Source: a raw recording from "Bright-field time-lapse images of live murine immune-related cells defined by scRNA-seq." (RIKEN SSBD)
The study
Single live mouse cells were filmed in bright field (Nikon Ti2-E inverted microscope, 20x objective), then isolated by an automated cell picker and profiled by single-cell RNA sequencing, which gave each cell its type. One set covers three cell lines (T cell, leukemia, hematopoietic progenitor); the other, primary peripheral blood mononuclear cells (CD4+ T, CD8+ T and B cells).

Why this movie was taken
It is one of many single-cell recordings in a collection pairing live images with a sequencing-based cell type, and was not chosen for what it shows. It follows one primary CD4+ T cell. There is no fluorescent marker: grey levels are optical contrast and depend on focus. One focal plane; 30 frames, 1 min apart, 0 to 29 min. The field is a 32 x 32 µm crop, enlarged 4x to 400 x 400 pixels (0.08 µm per pixel as shown; original 0.32 µm), with one fixed contrast. The crop appears to be re-centred on the cell in each frame (inferred), so travel across the dish cannot be read. No treatment or control is recorded; medium, temperature and substrate are unknown. Nothing inside the cell is labelled.

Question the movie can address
What do the cell's outline, size and internal contrast look like over 29 min, and do they change?

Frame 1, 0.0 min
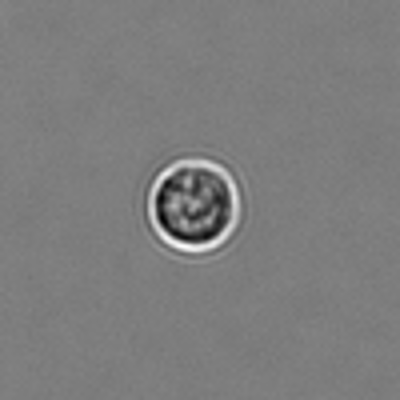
The cell is a primary mouse CD4+ T cell, typed afterwards by its own transcriptome. CD4+ T cells circulate in blood until a T-cell receptor recognises peptide on MHC class II, and then direct other immune cells through cytokines. From other work, a resting one is mostly nucleus, with patchy dense chromatin inside a thin shell of cytoplasm. A cortical actin network under the membrane, under myosin tension and linked to it by ERM proteins, keeps circulating lymphocytes round. Chemokine or adhesion signals can break that symmetry within minutes, giving a leading edge and a trailing uropod; receptor engagement can make the cell spread. The recording asks whether this cell holds its shape, size and internal texture for 29 min, with no recorded stimulus.

At the start the cell is unpolarised: its outline is nearly circular, about 6 to 7 µm across, with no lamellipodium, uropod or bleb, only a slight flattening along one side. That size suits a small, resting lymphocyte rather than an enlarged blast, though size alone does not prove quiescence. The smooth, continuous edge suggests an intact membrane. The mottled interior probably combines chromatin clumps with organelles in the thin cytoplasm, but nothing is labelled and the patches also depend on focus, so I cannot assign them.

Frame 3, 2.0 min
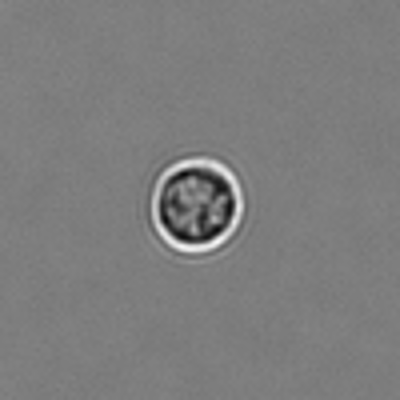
The T cell keeps its round, unpolarised shape while its interior partly rearranges within a minute or two. Its diameter stays at about 6 to 7 µm and its edge stays smooth, so there is no sign of a leading edge, uropod, spreading or swelling. By 2 min the outline is at most faintly oval and the earlier flattening has gone, a deviation too small to call polarisation.

Inside, the pattern of pale and dense patches at 1 min is hard to match to the start, but part of it survives in place to 2 min, notably a pale spot near one margin and a dense patch just off centre. A pale patch near another margin, set off by a dense band, is new at 2 min. Chromatin domains in other cells usually shift little over minutes, so wholesale remodelling is unlikely. More probably, the cell, or its nucleus alone, is turning or tilting unevenly and bringing different parts into the focal plane, with some organelle movement in the cytoplasm. A loosely attached cell could turn this way passively. The similar edge contrast argues against a large focus shift, but a small one could contribute.

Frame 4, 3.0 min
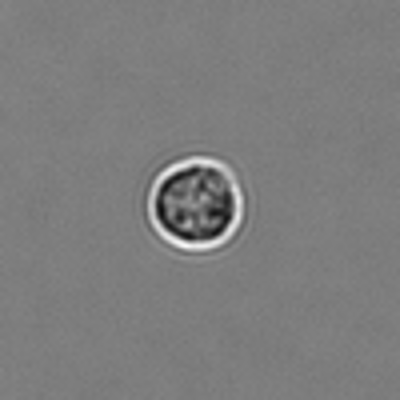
The T cell's outline becomes slightly uneven while its size stays essentially the same, so this is a small local change of shape rather than swelling or spreading. One flank is now flatter, and next to it a short arc of the margin bows out gently, ending in a faint kink. The edge contrast weakens along that arc but not elsewhere, so a focus shift of the whole cell would not easily explain it.

The cortex may be yielding slightly there, where actin or myosin tension is locally lower, or the cell may have turned a pre-existing irregularity into profile. The second is plausible because the interior has again changed pattern: the pale marginal patch and its dense band can no longer be recognised, as expected if turning continues. With no protrusion or uropod, one frame of mild asymmetry is not yet polarisation; it would need to persist or grow.

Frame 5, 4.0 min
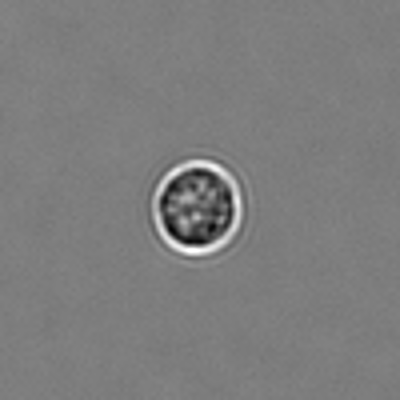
The T cell has smoothed out the unevenness of a minute ago, so that asymmetry did not develop into polarisation. The bowed arc, its kink and the flattened flank are gone. The margin is again continuous, with no new local gap in edge contrast; one side is fainter, but it has been so since the start, so that is probably optical rather than a feature of the cell. The outline is now a slight oval, longer than wide by less than a tenth. One axis has narrowed by about a twentieth while the other is nearly unchanged, a difference too small to call shrinkage.

Two explanations fit. Cortical actomyosin tension may have pulled a briefly yielding patch back into line, or the cell may have turned so that a lasting irregularity no longer lies in profile. A slightly non-spherical cell seen from a new angle would also account for the oval. Inside, smaller, more scattered pale patches replace the broader pattern, and none can be matched confidently to the last frame. This again fits turning, but organelle movement or a small focus change could contribute.

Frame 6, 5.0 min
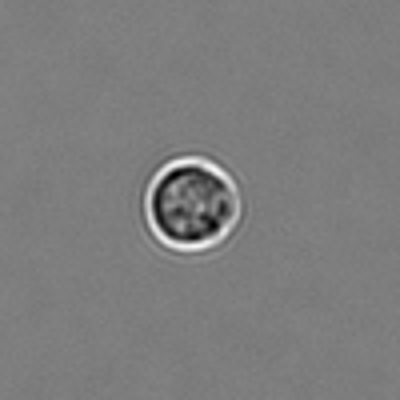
The T cell is asymmetric again: one side of its margin bows outward as a low, broad bulge, bounded by a straightened flank on one side and a faint kink on the other. The edge is weaker along this arc only, and the cell is 7 to 8% wider along that axis, with no clear change across it, so this is not general swelling.

The bulge resembles the arc at 3 min, and the pale area inside it, set off by dense material, recalls the marginal patch at 2 min. That recurrence makes a lasting feature turning in and out of profile more plausible, perhaps the pocket where a lymphocyte's cytoplasm and organelles gather beside the nucleus. Alternatively, a weak stretch of cortex may be yielding repeatedly under internal pressure, as in a shallow bleb. The bulge contains a dense spot, so it does not look like an empty, fluid-filled bleb, but out-of-focus material could mislead. There is still no lamellipodium or uropod.

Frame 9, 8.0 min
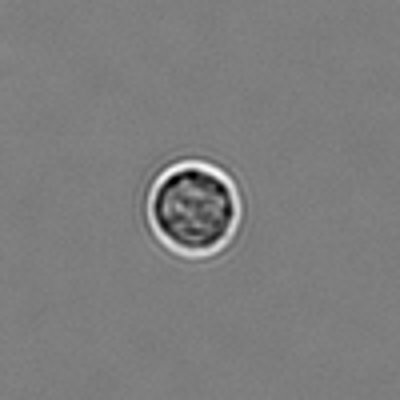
The T cell loses its broad bulge by 6 min and stays close to round through 8 min, with no clear change in size. The bulge therefore lasted no more than about two minutes in profile and did not become a leading edge or uropod. By 8 min the margin is slightly angular, with a faint corner on one flank, but this is much weaker than at 5 min.

A shallow bleb pulled back by cortical actomyosin could disappear this quickly, but so could a lasting pocket turned toward or away from the viewer. The interior still changes pattern every minute: scattered pale patches at 6 min, a dense marginal patch at 7 min, and finer streaks by 8 min. That keeps turning plausible, though organelle movement or small focus changes may contribute. Three minutes without a comparable bulge do not rule out a lasting pocket, since it could lie above or below the cell's visible profile.

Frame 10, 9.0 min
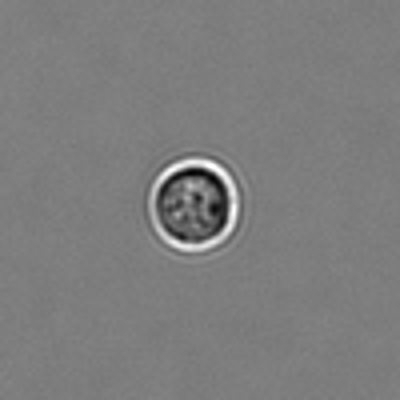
The T cell smooths its margin and looks slightly smaller in profile, but it is no rounder than a minute ago. The faint corners at 8 min are gone, leaving a slight flattening on one flank. Nearly every axis shortens, by up to about 7%, and only one stays the same, so the ratio of length to width remains about 1.05. The projected area falls by about 7%, the largest one-minute change so far. It reverses some of the increase seen up to 8 min, so a slightly irregular cell turning to a smaller profile, or a small focus change, is likelier than real loss of volume; one plane cannot tell. Even cortical actomyosin tension could smooth the corners.

The interior has also changed, from fine streaks to several compact dense spots, the strongest just inside the flattened flank. These could be chromatin clumps or organelles newly brought into the focal plane; chromatin condensing within a minute without a stimulus is less likely. The dark band inside the margin is now more continuous, so a small focus change probably contributes, which weakens this frame as evidence for turning. No leading edge or uropod has formed.

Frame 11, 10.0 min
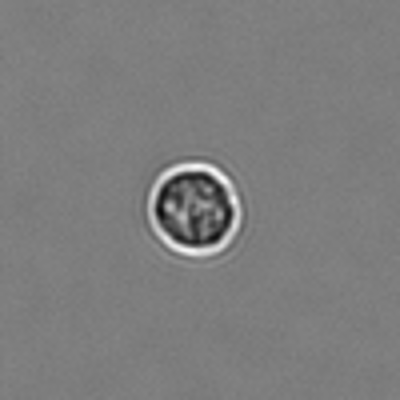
The T cell becomes angular again within a minute, so the smooth margin at 9 min did not last. One flank is now straightened and ends in a small kink, and beyond it a short arc bows out slightly. The cell is wider across this arc by about a twentieth, and at most a few percent narrower on the shortest axis, too little to call swelling. Its length now exceeds its width by about 8%.

This repeats part of the combination seen at 3 and 5 min in a milder form: a flat flank, a kink and a bowed arc. The edge contrast is uneven along the flank and kink, but unlike before it is not clearly weaker along the arc. The return after several minutes fits a lasting irregularity turning back into profile, but a cortex that repeatedly yields and is pulled back by actomyosin would look similar.

The compact dense spots have given way to pale patches near the margin and a dense streak running inward from it, with no spot traceable between frames. That again suggests turning, perhaps with organelle movement or a small focus change. No leading edge or uropod has formed.

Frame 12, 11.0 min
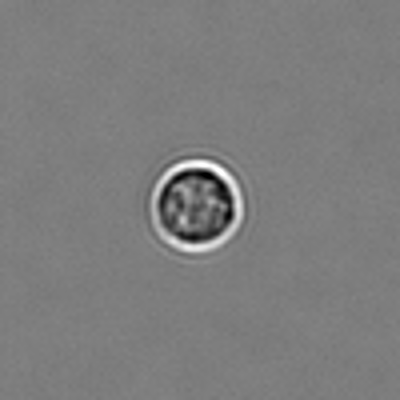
The T cell smooths its margin and becomes rounder within a minute, so the angularity at 10 min was as short-lived as the earlier episodes. The straightened flank and its kink are largely gone, leaving only a faint corner farther along the same side. The long axis shortens by about a twentieth while the short axis widens by a few percent, taking the ratio of length to width from about 1.08 to 1.03. The cell has therefore redistributed its outline rather than clearly swollen or shrunk. Cortical tension or a slight turn could do this.

The interior changes less completely than in most earlier intervals. The dense streak from the margin has faded, but a dense patch flanked by pale spots on the opposite side from the corner seems to persist, displaced by roughly half a micrometre. If that match is right, it suggests a small turn of the cell or nucleus, or local organelle movement, rather than wholesale rearrangement. The dense band inside the margin is darker and broader on one side, so a slight tilt or focus change may contribute. There is still no leading edge or uropod.

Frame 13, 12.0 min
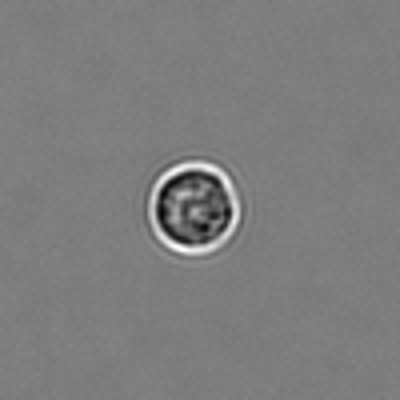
The T cell flattens one flank again while keeping its overall size, so the smoothing at 11 min lasted no more than about a minute in profile. The straightened stretch now ends in a blunt corner, close to the faint corner seen a minute ago. Both axes change by only a few percent, and the rest of the margin stays rounded, so neither swelling nor polarisation is evident. Unlike the episodes at 3 and 5 min, no broad arc bows out beside the flat flank. Uneven cortical tension could flatten it, but so could a slight turn of a cell that is not quite spherical.

Inside, compact dense spots appear near the corner, and a hooked dense band borders a pale central patch. The patch I tentatively matched at 11 min may have become part of this band, but the match is too uncertain to measure a turn. The spots could be chromatin or organelles brought into focus. The dense rim is also thinner, so a small focus change probably contributes.

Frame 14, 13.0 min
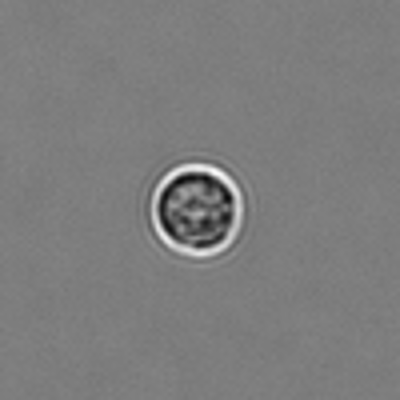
The T cell's interior appears to turn within the plane by about 35 degrees in a minute. Rotated by that amount, the hooked dense band and pale centre of a minute ago largely line up with a dense arch above a pale centre now, and the dense patches along the rim also fit better than in place. This is the clearest sign so far of turning, though a chance resemblance is not excluded, and it does not show whether the whole cell or mainly the nucleus turned.

The flat flank and blunt corner are gone and the outline is nearly round, so that flattening lasted no more than about two minutes in profile. Both axes stay within a few percent, again without swelling, spreading or polarisation. A faint indentation now interrupts the margin, beside a slightly fuller arc. This is a mild echo of the earlier bowed arcs, explicable by either a lasting irregularity in a new orientation or a local yielding of the cortex.

Inside that arc, a dense crescent follows the margin, separated from the interior by a thin pale line. It could be cytoplasm gathered beside the nucleus, but diffraction at the curved edge could produce similar banding.

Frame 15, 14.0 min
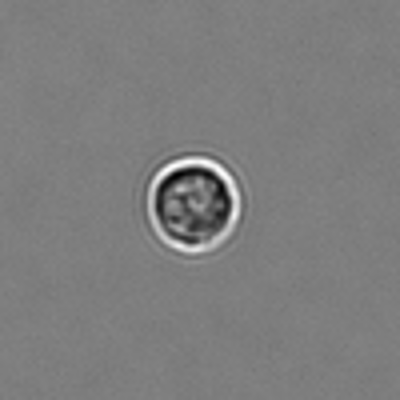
The T cell probably goes on turning in the same direction. Its marginal crescent, again lined by a pale band, now lies farther along the margin, and a turn of about 35 to 40 degrees, like the one a minute ago, brings the whole peripheral zone into register. The crescent is therefore more likely the same structure carried round than a new one. The outline also matches best after a similar turn, although it is so nearly round that this is weak evidence. The deeper interior does not line up at that angle, so some tilt, organelle movement or focus change must contribute, and the thicker dense rim on the opposite side fits that.

The cell also lengthens by about a twentieth along one axis with almost no change across it, becoming a slight oval rather than swelling. The fuller arc of a minute ago is now slightly flattened, with a shallow dent and a weaker edge. Such a stretch changing curvature within a minute could be cortex yielding and recoiling, or an irregularity seen from a new angle as the cell turns. There is still no leading edge or uropod.

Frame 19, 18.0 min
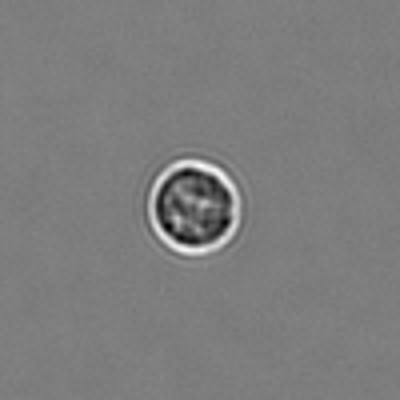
The T cell first switches the direction of its slight oval, narrowing by about 6% along its former long axis by 15 min. It then flattens one flank at 16 min and keeps it flattened through 18 min, its most persistent asymmetry so far. At 17 min the flank is slightly dented and the neighbouring margin bows out as a low bulge; by 18 min both are milder. Overall size is essentially unchanged, so the cell is not swelling, and with no leading edge or uropod it is not clearly polarised.

The flat flank stays in nearly the same orientation from 16 to 18 min, and the outlines at those two times match closely. The interior is lost between 15 and 16 min, but part of its pattern, including a pale area above a dense one, survives in place from 16 to 17 min and becomes hard to match by 18 min. So there was little in-plane turning while the flank was flat, and only the last of these minutes hints at an interior changing beneath a steadier cortex; tilting or a small focus change could do the same. At 17 min a pale strip separates the bulge's margin from a dense inner boundary, as expected for a cytoplasmic pocket beside the nucleus or a shallow bleb; edge diffraction could mimic it. Locally uneven actomyosin tension could hold the flank flat.

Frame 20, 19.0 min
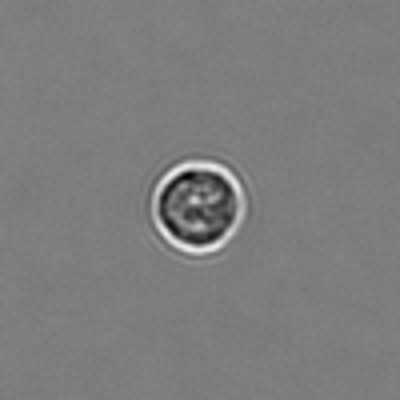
The T cell releases its flattened flank within a minute, so its most persistent asymmetry lasted about two to four minutes and then resolved without polarisation. That flank now curves smoothly. The former long axis narrows by about 4 to 5% while the short axis widens by about 2%, which makes the cell rounder without measurable change in size. The neighbouring margin, which had a faint indentation, is now a gently full arc with a weaker edge, and the stretch beyond it is mildly straightened. Relaxation of locally uneven cortical tension could move the asymmetry along the margin like this, as could a slight tilt.

Inside, the deeper interior changes to two pale spots separated by a dense patch. Dense patches lie along the rim in places similar to those of a minute ago, one lengthened into a band. The rim as a whole, however, matches no better than at unrelated moments. Their apparent stability therefore does not separate nuclear turning from turning of the whole cell, and organelle movement or a small focus change could also contribute.

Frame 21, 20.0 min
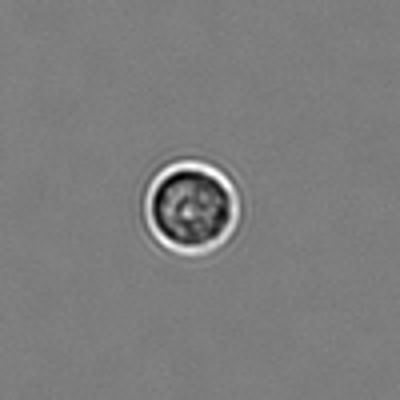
The T cell becomes nearly round again, so the weak-edged arc seen a minute ago did not grow into a protrusion. That arc is less prominent and its edge contrast has partly recovered. Only a faint corner on one shoulder and a slight straightening on the lower flank on the same side remain. Both axes match the last frame to within a few percent, so the cell has redistributed its outline without measurable swelling or shrinkage. Cortical tension evening out would do this, as would a slight tilt.

The deeper interior now shows one pale spot partly enclosed by a dense arc, which cannot be matched confidently to either earlier pale spot. A dense patch lies just inside the formerly weak-edged margin, but neither the rim nor the interior as a whole matches the last frame better than unrelated moments, so this is no evidence for a steadier periphery. The dense rim is darker and more continuous around much of the cell and the edge contrast is higher all round, so a focus change probably contributes, alongside any turning or organelle movement.

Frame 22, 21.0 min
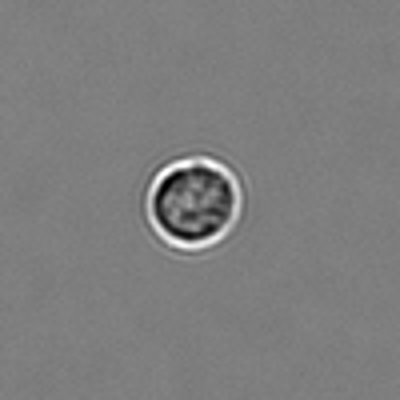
The T cell becomes clearly oval and forms a small, sharp kink in its margin within a minute, so the near-round shape at 20 min was again temporary. Two nearly opposite flanks are straightened, one of them beside the kink, and the cell lengthens by about 5% on one axis while narrowing by about 4% on the other. Its length now exceeds its width by about 9%, among the largest departures from a circle so far. The projected area is unchanged, so the cell has not measurably swollen, shrunk or spread. The edge contrast drops right at the kink, which a focus shift of the whole cell would not easily explain. A local mismatch in cortical actomyosin tension could pucker the membrane this way, as could a fold or cytoplasmic pocket tilting into profile. Paired opposite flanks could reflect tension around the margin or a non-spherical cell tilting. There is no leading edge or uropod.

Inside, the enclosed pale spot has gone, and two short dense bands now lie nearly end to end. The dense rim patch just inside the margin is no longer distinct, and others appear on either side of it. Whole-cell tilting and nuclear turning are both plausible, with organelle movement or a focus change possibly contributing.

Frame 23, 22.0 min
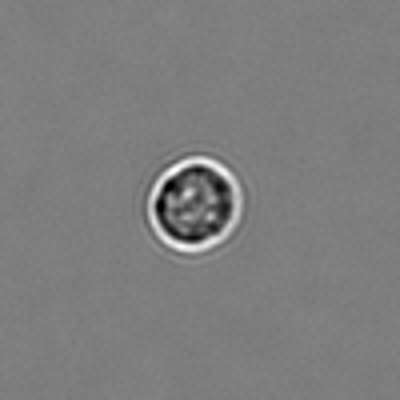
The T cell smooths out its sharp kink within a minute but stays oval and angular, so the pucker was transient while the overall asymmetry was not. The margin is now continuous where the kink was. The two nearly opposite flanks flattened a minute ago are still flattened in almost the same places, one straight and the other now with a shallow dent. Length still exceeds width by about 8%, and the long axis has swung partway toward the former kink. No axis changes by more than a few percent and the size is the same, so the cell has not swollen. A shape held for two successive minutes could reflect uneven cortical actomyosin tension, or a non-spherical cell lying in much the same orientation. No leading edge or uropod has formed.

Inside, the two dense bands have given way to several compact pale spots, and the formerly continuous dense rim along one straightened side has broken into separate patches. These could be organelles or chromatin newly in focus, as tilting or nuclear turning would produce, but the broken rim suggests a focus change also contributes. No single patch can be matched confidently to an earlier structure.

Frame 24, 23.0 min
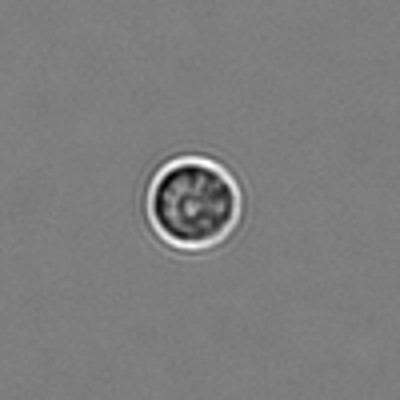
The T cell rounds up within a minute, so the oval, angular outline of the last two minutes did not persist. The straightened flank curves again, and the shallow dent opposite has nearly filled, leaving a slight flattening there. The former long axis shortens by about 4 to 5% and the short axis widens by about 5%, bringing their ratio from about 1.08 to 1.04 with no change in projected area. This is a return toward a circle, not a change in volume. Evening out of cortical actomyosin tension would do this, as would tilting to a rounder profile. No leading edge or uropod has formed.

Inside, the scattered pale spots give way to a pale centre partly enclosed by a dense arc, with short dense spokes running inward from the rim. The dense rim is again nearly continuous along the formerly straightened side. This interior resembles that at 20 min, in nearly the same orientation, more closely than unrelated moments resemble each other. The enclosed pale spot is therefore probably the same structure, back in view after two minutes out of it. A reversible tilt or focus change would do that; lasting remodelling of chromatin would not.

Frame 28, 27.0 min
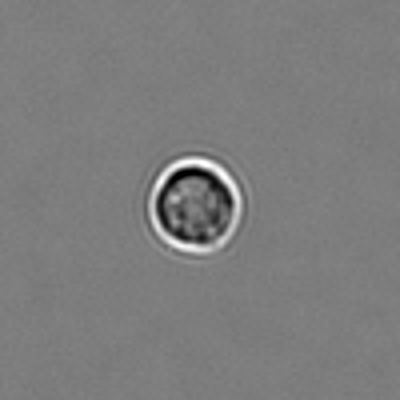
The T cell stays nearly round through 24 min, then alternates between faintly angular and rounder outlines, with no net growth. By 27 min it has two straightened flanks and a low, blunt bulge at one end. The long axis is longer by only about a twentieth and the width unchanged, so it is not swelling, and there is no leading edge or uropod. A small corner with a weak edge at 26 min precedes the bulge and lies a short way along the margin from it. A yielding patch of cortex could shift like this, as could a lasting irregularity tilting.

The pale centre and its dense arc remain recognisable in place at 24 min, so some internal structure can survive a minute. They are lost by 25 min, giving way to a streak, then scattered spots. A dense crescent beneath one margin is strong at 25 and 27 min but weaker between, more like repeated tilt or focus change than cytoplasm gathering there. Nuclear turning or organelle movement remains possible.

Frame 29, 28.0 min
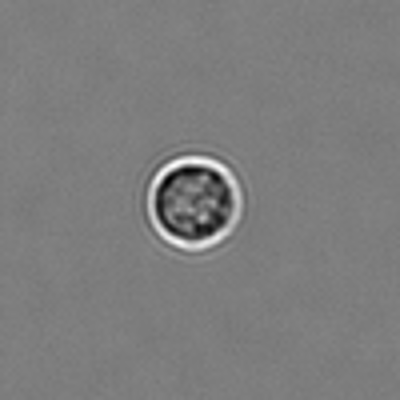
The T cell rounds up again within a minute, so the low bulge and two straightened flanks at 27 min did not become a leading edge or uropod. The cell shortens by about 5 to 6% along the axis of the bulge and widens by 2 to 3% across it. This is a return toward a circle without measurable swelling or shrinkage. A faint corner remains near the end that bulged, beside a slightly straightened stretch with a weaker edge. Cortical actomyosin evening out its tension could do this, as could a slight tilt of an irregular cell.

The dense crescent beneath the opposite margin has thinned, and several compact pale spots now lie among dense patches. This interior, and especially its rim, resembles that at 26 min in the same orientation, whereas it matches the last frame no better than unrelated moments. The pattern at 27 min was thus probably a brief excursion from which the cell returned. A small tilt out and back, or a focus change out and back, would explain both that and the passing bulge in profile; a cortex that yielded and recoiled could explain the bulge but not as simply the interior.

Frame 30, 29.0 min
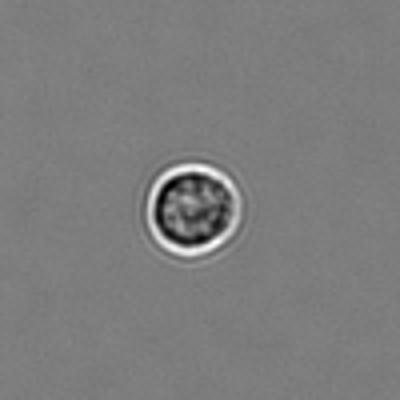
The T cell ends the recording mildly angular again, so the rounding at 28 min lasted only about a minute. Two flanks have straightened, and between them the margin forms a low, blunt bulge with a weaker edge. Both axes stay within a few percent, so this is redistribution of the outline without swelling. Local yielding of the cortex or a slight tilt of an irregular cell would look the same.

Inside, a hooked dense band now cups a pale centre, and the pale spot I tentatively followed at 28 min can no longer be identified with confidence. Tilt, nuclear turning, organelle movement and a small focus change all remain possible.

Over 29 min the cell keeps its size and never forms a lasting leading edge or uropod, which is compatible with a resting lymphocyte but does not prove quiescence. Its small asymmetries recur and resolve, mostly within minutes. Separating cortical activity from turning would need membrane and nuclear labels, with several focal planes.

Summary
This primary CD4+ T cell stays small, about 6.8 µm across at its edge, and essentially round for 29 min. In resting lymphocytes, active ERM proteins tie the membrane to cortical actin and help maintain membrane tension and symmetry, which chemoattractants can break (PMC7073024). Here small asymmetries repeatedly appear and resolve. The margin bows out at 3 and 5 min, a flank flattens from 16 to 18 min, the cell is oval with two opposite flattened flanks at 21 and 22 min, with a sharp kink at 21 min only, and a low bulge appears at 27 min. The cell is nearly round at 13, 20 and 23 min and ends mildly angular, with a weak-edged bulge. None of these becomes a lamellipodium, uropod or lasting polarity.

Inside, dense and pale patches change in most intervals, but not all. Part of the pattern survives in place from 16 to 17 min and most clearly from 23 to 24 min. It appears to turn by about 35 degrees from 12 to 13 min, and the rim goes on by a similar angle to 14 min. The patches probably combine chromatin and cytoplasmic organelles, brought into view by turning, tilting, organelle movement or focus change. The behaviour is compatible with a resting lymphocyte, but does not prove quiescence or identify the cause of the shape changes.

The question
The movie partly answers it. Size is answered clearly within this one profile: the mean diameter stays between 6.7 and 7.0 µm with no trend, so the cell does not visibly swell, shrink or spread (compare 0, 13 and 29 min). The outline is also clear: near-circular, with length never more than about a tenth greater than width, and mild, brief irregularities, seen at 5, 21 and 29 min. Internal contrast plainly changes, but the cause is only partly resolved: turning is likely in a few intervals, while elsewhere tilt and focus cannot be separated. One plane cannot give true volume, and one untreated cell gives no basis for saying what is typical of CD4+ T cells.

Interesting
First, weak-edged arcs and kinks recur (3, 5, 14, 19, 21, 27 and 29 min). They could be patches of cortex yielding and recoiling, or one lasting irregularity turning into profile. I am confident of the recurrence, not the cause. Membrane and F-actin labels in fast three-dimensional imaging, with and without a myosin inhibitor, would test this.

Second, the interior and then the rim appear to turn the same way from 12 to 14 min, by about 70 degrees in all. This is the best evidence for turning here, at moderate confidence, but the near-round outline cannot show whether the cortex turned too. A nuclear dye and fixed membrane marks followed through focal stacks would separate a turning nucleus from a rolling cell.

Third, interiors sometimes return: 23 min resembles 20 min, and 28 min resembles 26 min more than the minute between. That favours reversible tilt or focus change over lasting remodelling, at moderate confidence. Focal stacks taken each minute would tell tilt from focus.

Fourth, a pale strip lay between the bulging margin and a dense inner boundary at 17 min. It could be cytoplasm gathered beside the nucleus, a shallow bleb or diffraction; confidence is low. Nuclear, centrosome and membrane labels would show whether a pocket exists and whether bulges form there.

